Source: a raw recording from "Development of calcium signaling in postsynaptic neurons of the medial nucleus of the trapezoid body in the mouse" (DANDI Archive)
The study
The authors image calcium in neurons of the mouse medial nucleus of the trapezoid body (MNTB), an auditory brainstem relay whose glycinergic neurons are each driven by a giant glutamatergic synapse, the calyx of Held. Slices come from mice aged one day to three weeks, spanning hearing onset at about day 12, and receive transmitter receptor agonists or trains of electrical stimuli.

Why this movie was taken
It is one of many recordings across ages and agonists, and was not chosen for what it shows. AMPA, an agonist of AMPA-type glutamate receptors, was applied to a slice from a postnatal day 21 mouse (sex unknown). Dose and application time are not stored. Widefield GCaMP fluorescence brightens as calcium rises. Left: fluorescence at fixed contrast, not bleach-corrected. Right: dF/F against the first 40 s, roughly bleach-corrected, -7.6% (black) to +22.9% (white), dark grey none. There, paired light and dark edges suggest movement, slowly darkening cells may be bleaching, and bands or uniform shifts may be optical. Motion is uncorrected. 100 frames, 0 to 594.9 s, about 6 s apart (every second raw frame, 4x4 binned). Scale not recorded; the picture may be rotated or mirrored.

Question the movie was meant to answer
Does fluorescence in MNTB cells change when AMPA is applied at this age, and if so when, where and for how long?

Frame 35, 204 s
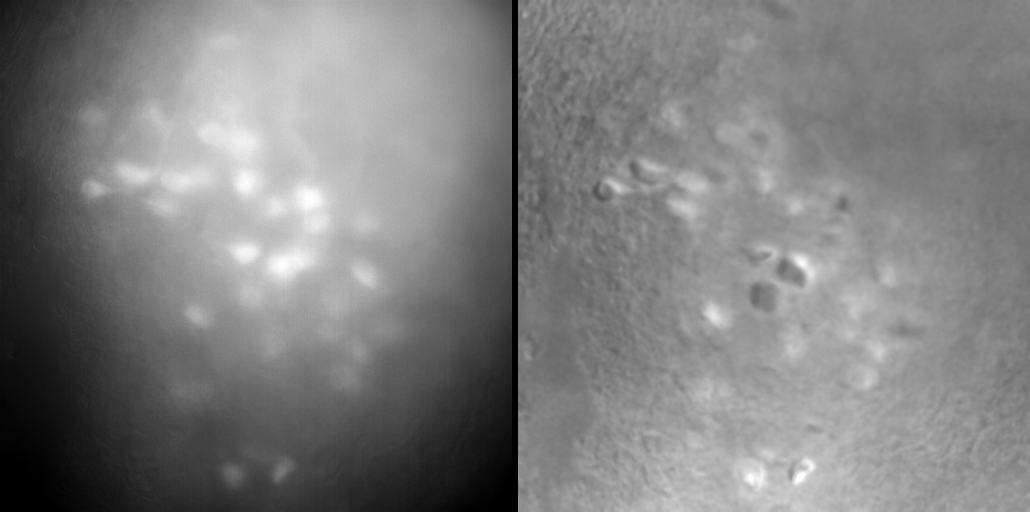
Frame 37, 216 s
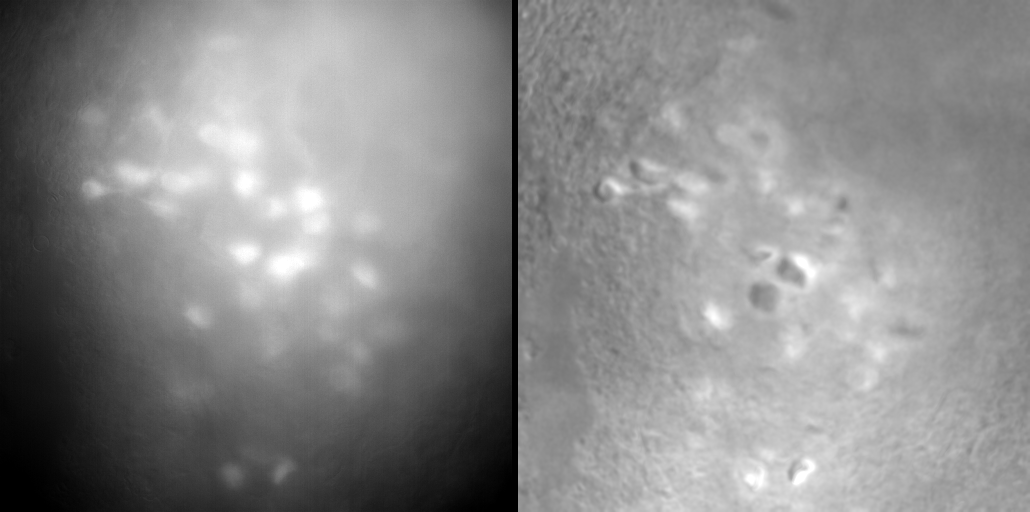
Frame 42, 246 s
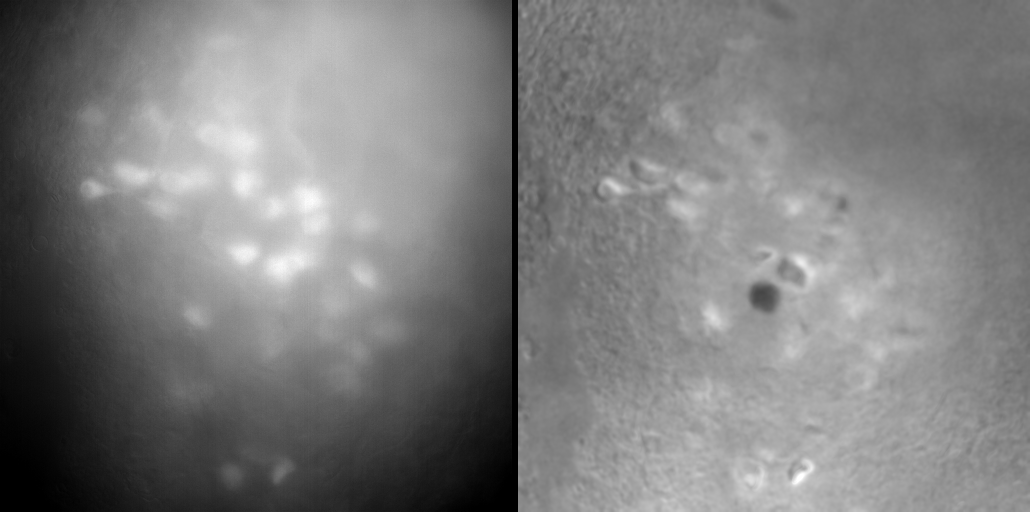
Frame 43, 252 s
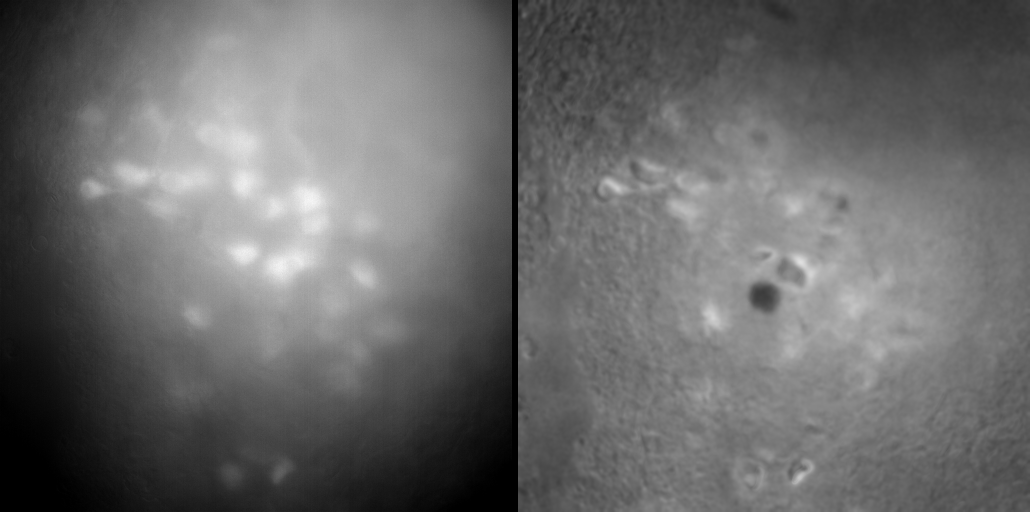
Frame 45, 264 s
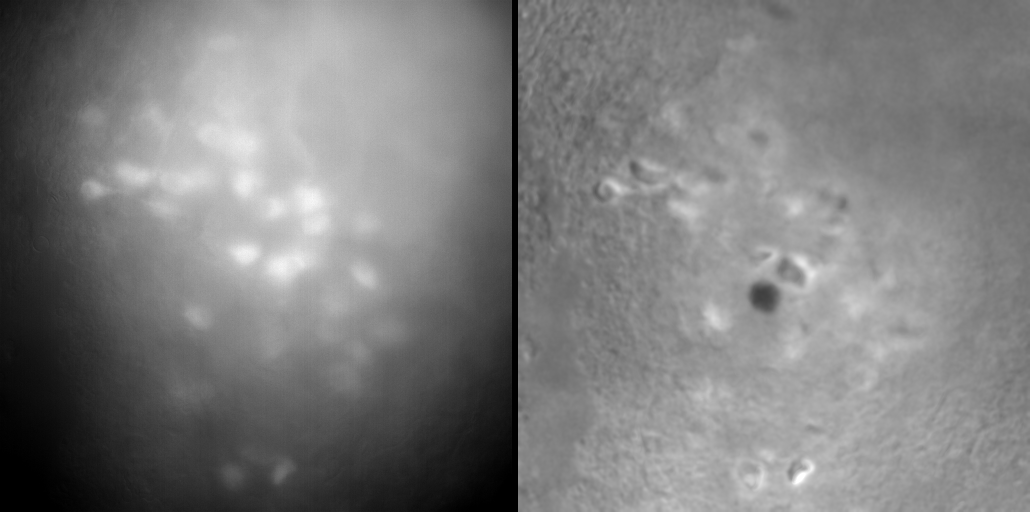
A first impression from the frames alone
One MNTB neuron loses its GCaMP signal around the population peak, and its neighbours do not. Seen: this soma darkens slowly and evenly from about 48 s, stays visible at 216 s, is much darker at 234 s and forms a sharply outlined deficit by 246 to 252 s. It never returns in raw fluorescence up to 595 s. The angular soma almost touching it keeps its place and outline, so a focus or position change of the tissue explains the loss poorly. Known: soluble GCaMP escapes when the plasma membrane is breached, while a calcium fall alone should reverse and leave basal fluorescence. Inference: the cell probably became permeable, emptying over tens of seconds. The coincidence with peak calcium load suggests AMPA overload hit an already weak cell. The earlier notes report a similar loss in a DHPG recording from the same animal, so slice damage alone may be enough. The slow fade beforehand could be bleaching or an early sign of failure.

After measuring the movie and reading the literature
A weakly responding neuron abruptly loses its sensor
In a mouse brainstem slice, one evenly filled nerve cell that reacted only weakly to AMPA suddenly lost most of its fluorescent calcium-sensor signal within about half a minute and never regained it; three similar losses in two other recordings, one with a different drug, suggest damaged slice cells breaking open, though leakage itself was not tested.

Leakage and its cause are not tested here: there is no dye, red-channel or drug-free movie, and a search for a halo of escaping sensor found none that is clear. What is seen is a real loss. One round soma of 30 cells breaks from its slow fade at 216-222 s, at the population calcium peak, and falls with a time constant of about 14 s to a level from which it never recovers in six minutes. Position and sharpness do not step then, the soma is unsaturated, and neighbours persist.

The timing invites an AMPA overload story, and three results argue against it. First, once scattered light is subtracted, this cell is the weakest or second-weakest responder of 30 by three background methods and both display exponents. Against that, its plain core dF/F ranks only 6 of 30, +13.6% where the median is +16.5%, so the weak response depends on the subtraction. Second, a search for abrupt single-cell losses found one in the same animal under DHPG, steady for seven minutes and then almost gone within 30 s. Third, two P7 cells are lost at about 180 and 350 s; they rank 3-5 of 21 after subtraction. All four cells have time constants of 9-14 s, coarsely sampled at 6 s. Two other movies show none and one moves too much to judge.

The first, in-focus frames show an evenly filled soma beside cells with a darker nuclear area. Filled cortical slice neurons are injured, and 39 of 39 failed to respond to NMDA puffs or seizures (PMC11232372). The simplest account is a neuron already damaged, probably by slicing, whose membrane failed. That is inference; quenching in a dying cell would look alike. Nor does weakness predict loss: four other weak P7 cells, one sharply filled, faded without a break, and filling does not separate lost from kept cells at P7.

Could processing have made it? The movie keeps every second raw frame, binned 4x4, with 8-bit fixed contrast. These limit timing and absolute size, but cannot remove one cell and spare its neighbours; the loss is in the raw panel. The uncorrected focus drift and the dF/F baseline do exaggerate how sharp the hole looks.

So the reader's membrane-failure idea is plausible, and the AMPA overload link is not supported, though not excluded by four cells. The passages of the source paper I read or searched do not mention vanishing cells. What remains new is the abrupt loss caught in time in MNTB, a modest addition whose use is to flag such cells before averaging.

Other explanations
(1) AMPA calcium overload killed this cell at the population peak: about 15%. For: onset coincides with the peak; no drug-free movie to give a background rate. Against: weak response by background-corrected measures, the same event under DHPG (1 of 4), and P7 losses about 40 and 210 s after the AMPA rise began. Indirect help by AMPA (swelling, potassium) is untested. (2) Quenching in an intact or dying cell (acidification, calcium collapse) with protein retained: about 12%; pixels cannot separate it from leak, and the absent halo is neutral to slightly in its favour. (3) Out-of-focus motion or detachment: about 7%. For: slow focus drift. Against: no step in sharpness, in-place fade, neighbours unchanged. (4) Bleaching or display artefact: under 2%; abrupt, single-cell and visible in the raw panel.

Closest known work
PMC11232372 (opened by passages): acute neonatal neocortical slices, GCaMP6s plus propidium iodide; GCaMP-filled neurons are injured, most abundant near the surface, and 39 of 39 did not respond to NMDA puffs or seizure activity. Same: filled, poorly responding injured neurons in slices. Left as new: the abrupt loss of single such cells caught in time, in MNTB; not found in the passages read. PMC3008710 (opened): loss of GFP from cortical astrocytes after photothrombosis read as lysis. Same: loss of a cytosolic fluorescent protein taken as lysis. Differs: astrocytes, ischaemia, hours. PMC9313431 (abstract only): glutamate overload and delayed calcium deregulation in cultured neurons, relevant to the AMPA rival. Nine searches found no MNTB case.

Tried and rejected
Focus/position step: none at the event. Saturation: not in this soma. Display exponent: both tried; 1.2 only partly settled. Halo: near ring minus far ring did not rise at onset in 3 of 4 cells, and then fell (main -0.6 to -0.8%, DHPG to -1.4%, P7 first cell -0.6%); in the other P7 cell it drifted up from before onset (+0.26 at frame 30 to +0.71 at frame 37), so it is unclear. Specific pre-loss brightening: none resolved at 6 s. P14 candidate (168,237) rejected as AMPA peak decay plus defocus. P21 237 candidates rejected as field-wide movement. My first wording, that this cell hardly responded, holds only after background subtraction. First script failed on an import.

